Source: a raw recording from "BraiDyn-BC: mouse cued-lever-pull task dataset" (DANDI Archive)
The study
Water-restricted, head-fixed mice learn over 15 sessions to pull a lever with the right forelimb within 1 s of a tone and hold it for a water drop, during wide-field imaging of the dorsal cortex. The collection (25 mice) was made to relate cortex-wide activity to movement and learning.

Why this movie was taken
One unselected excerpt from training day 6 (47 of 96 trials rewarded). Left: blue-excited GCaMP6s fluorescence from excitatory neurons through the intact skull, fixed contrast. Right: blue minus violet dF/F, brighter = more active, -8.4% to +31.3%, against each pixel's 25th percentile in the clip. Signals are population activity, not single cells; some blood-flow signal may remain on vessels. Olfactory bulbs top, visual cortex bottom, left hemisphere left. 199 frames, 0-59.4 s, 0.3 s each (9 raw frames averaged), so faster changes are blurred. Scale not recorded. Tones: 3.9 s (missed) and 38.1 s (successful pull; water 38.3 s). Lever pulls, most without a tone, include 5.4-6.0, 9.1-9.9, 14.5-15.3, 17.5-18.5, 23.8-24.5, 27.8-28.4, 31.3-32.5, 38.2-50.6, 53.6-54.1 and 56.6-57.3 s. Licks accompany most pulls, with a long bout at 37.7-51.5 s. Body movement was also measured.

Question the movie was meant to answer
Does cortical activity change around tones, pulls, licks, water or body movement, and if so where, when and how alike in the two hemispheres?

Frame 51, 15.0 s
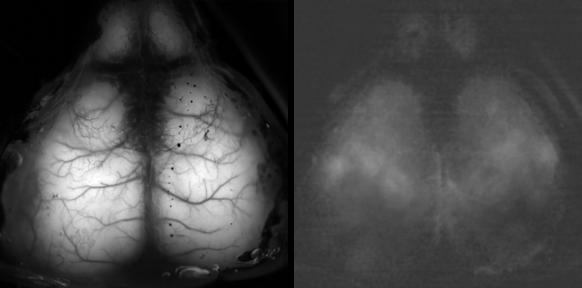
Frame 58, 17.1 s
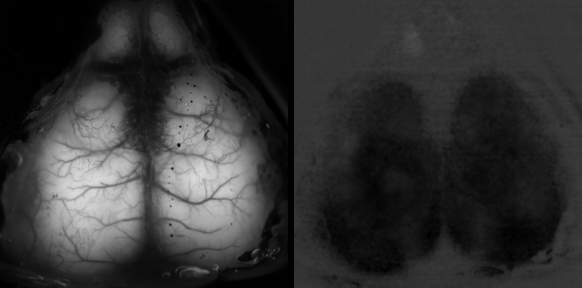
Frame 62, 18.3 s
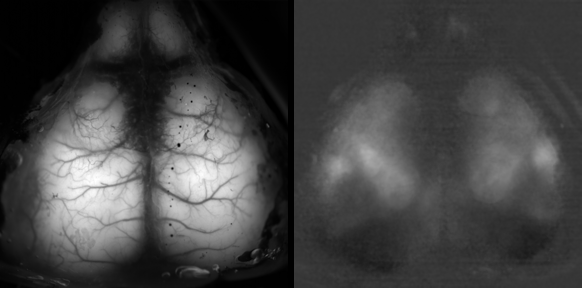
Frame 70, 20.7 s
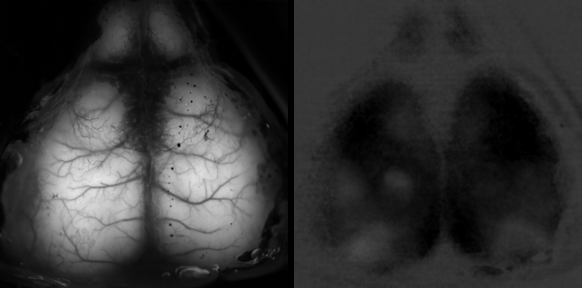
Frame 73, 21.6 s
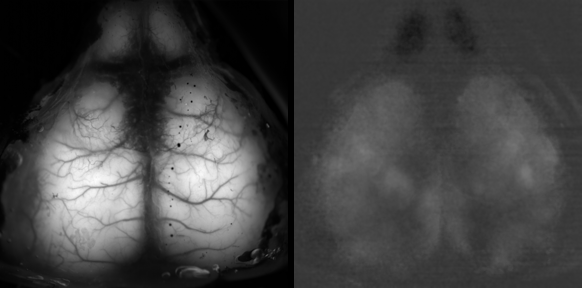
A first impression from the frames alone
A compact low in ipsilateral limb cortex recurs before several pulls. Shortly before four separate pulls (8.4, 13.5, 23.7, 37.2 s), right limb cortex holds a compact dark spot deeper than its left counterpart. In the last three, medial frontal cortex is already raised. The spot is no bigger than a limb area, so it is not just the general low. The frames show its recurrence and side. Active suppression of the non-pulling side, or a still, unloaded left paw, is inference. The notes say raw fluorescence was slightly raised in limb cortex near 37 s, so the blood correction may deepen or create part of it.

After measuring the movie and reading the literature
A right limb-cortex dip, loosely linked to pulls
In one recording of one mouse, a small dark spot appears in the right limb cortex at a few quiet moments; it came before only 6 of 14 lever pulls, and about half of its right-left difference comes from the blood-flow correction rather than the calcium signal.

The question is whether limb cortex on the pulling side goes quiet before a pull. The decisive tests, with separate violet frames, left-paw video and whole sessions, cannot be run on this clip.

The dark spot exists. At 4 of 4 named times the right minimum is deeper than the left, but only 3 share a place: the 8.4 s low is more anterior and lateral, and at the medial site the right is then higher. The 13.5 s low is a band on both sides. The 35.4-37.8 s episode is the clearest. The left dips too, more weakly. Medial frontal cortex is raised in the last three.

The link to pulls is loose. Right-left difference before 14 pulls is no lower than at random times (8 of 14, p 0.50). A right spot precedes 6 of 14 pulls, more than the 3.4 expected at one threshold (p 0.035) but not at a stricter one (4 of 14, p 0.17). That first result favours the first reader, as does day 7 of the same mouse (3 of 11, p 0.061). Day 2 does not (4 of 14, p 0.71), nor do two other mice (1 of 16, 0 of 12). Before three pulls here the right is higher. Pulls come every few seconds, so choosing lows from an excerpt favours an anticipatory look.

What makes it dark? Violet, recovered as raw blue minus corrected, supplies 43-60% of the right-left gap at the three medial-site events once baselines are removed, and outlines vessels there. Full-weight subtraction probably deepens the spot, since vessels suggest 0.65-0.88. The rest is in blue: a local hole remains, and at weight 0.8 the right is -3.5 against 0.0 on the left. So processing could have produced about half, not all. Averaging to 0.3 s should not create a 2 s spot; floor clipping affects some troughs but not 37.2 s.

Limb cortex on both sides follows movement (rho 0.7-0.9). In this movie right-spot frames fall in still periods more than chance (19 of 29, p 0.025), yet stillness does not predict the side (rho +0.13). The best account is an ordinary bilateral fall between movements, with a right-sided excess in this mouse that correction enlarges. The cause of the calcium part is open. Active suppression is untested and not supported.

Mitelut et al. (PMC9671502) already report a limb and motor low with reduced movement before self-initiated pulls. Only the right-sided excess is left, in one mouse. The dataset paper does not discuss it; its Fig. 7c may plot pre-pull maps.

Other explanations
(a) Active pre-pull suppression of the non-pulling side: about 8%. For: right spot before 6/14 pulls, p 0.035 at one threshold; day 7 3/11, p 0.061. Against: p 0.17 at the other threshold, no pull-locked R-L (p 0.50), day 2 p 0.71, no support in two other mice, 8.4 s at a different site.
(b) Entirely a correction artefact: about 12%. For: violet R +6.9 against blue R +2.1 at 37.2 s. Against: hole in blue, survival at weight 0.6-0.8.
(c) A still or unloaded left limb as the whole cause: about 9%. Not testable without paw video or left-limb load.
(d) Noise: about 1%; the main episode lasts 2.4 s.
Selection contributes to all: pulls come every 3-4 s, so troughs lead the next pull by only 0.1-3.0 s.

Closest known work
PMC9671502 (Mitelut et al. 2022; passages opened) is the nearest: self-initiated right-paw pulls, wide-field GCaMP, a negative phase in limb and motor cortex starting about 5 s before rewarded pulls, with less body movement. Same: limb low with stillness before pulls. Differs: lever-pull ROIs shown are left-hemisphere, no ipsilateral spot in the passages read, no blood-flow correction. Left as new: only the right-sided excess in this mouse.
PMC12119086 (passages opened): activity-independent GFP changes vary over dorsal cortex with behaviour, and isosbestic correction is hard to do accurately; supports the caution.
PMC8393214 (not opened, opening seen): human fMRI ipsilateral deactivation, analogy only.
PMC12307678 (opened): dataset paper, no such claim.

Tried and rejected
Needed but not possible here: separate violet recording, left-paw video, whole sessions, still periods with no pull following, pull latency or success.
Run: pull-locked R-L in corrected, blue and inferred violet, two limb sites, five pulling movies: low-side p 0.19 or above for corrected and blue; violet in another mouse was the only extreme. Pull-triggered averages recover the bilateral fall and rise, so alignment works. Spot-before-pull test: came out partly for the claim, see observation. Stillness: spot frames p 0.025 in main, but R-L rho +0.13 here and -0.17 to -0.39 elsewhere, so stillness does not explain the side. Fixed right-left gain: slope 0.98 in main, rejected. Duplicate frames: none. ROI regression of blue on violet: negative slope, because violet lags and mirrors activity, not usable.
My first draft said violet was more than half of every event and that the spot was not tied to pulls; a check narrowed both.

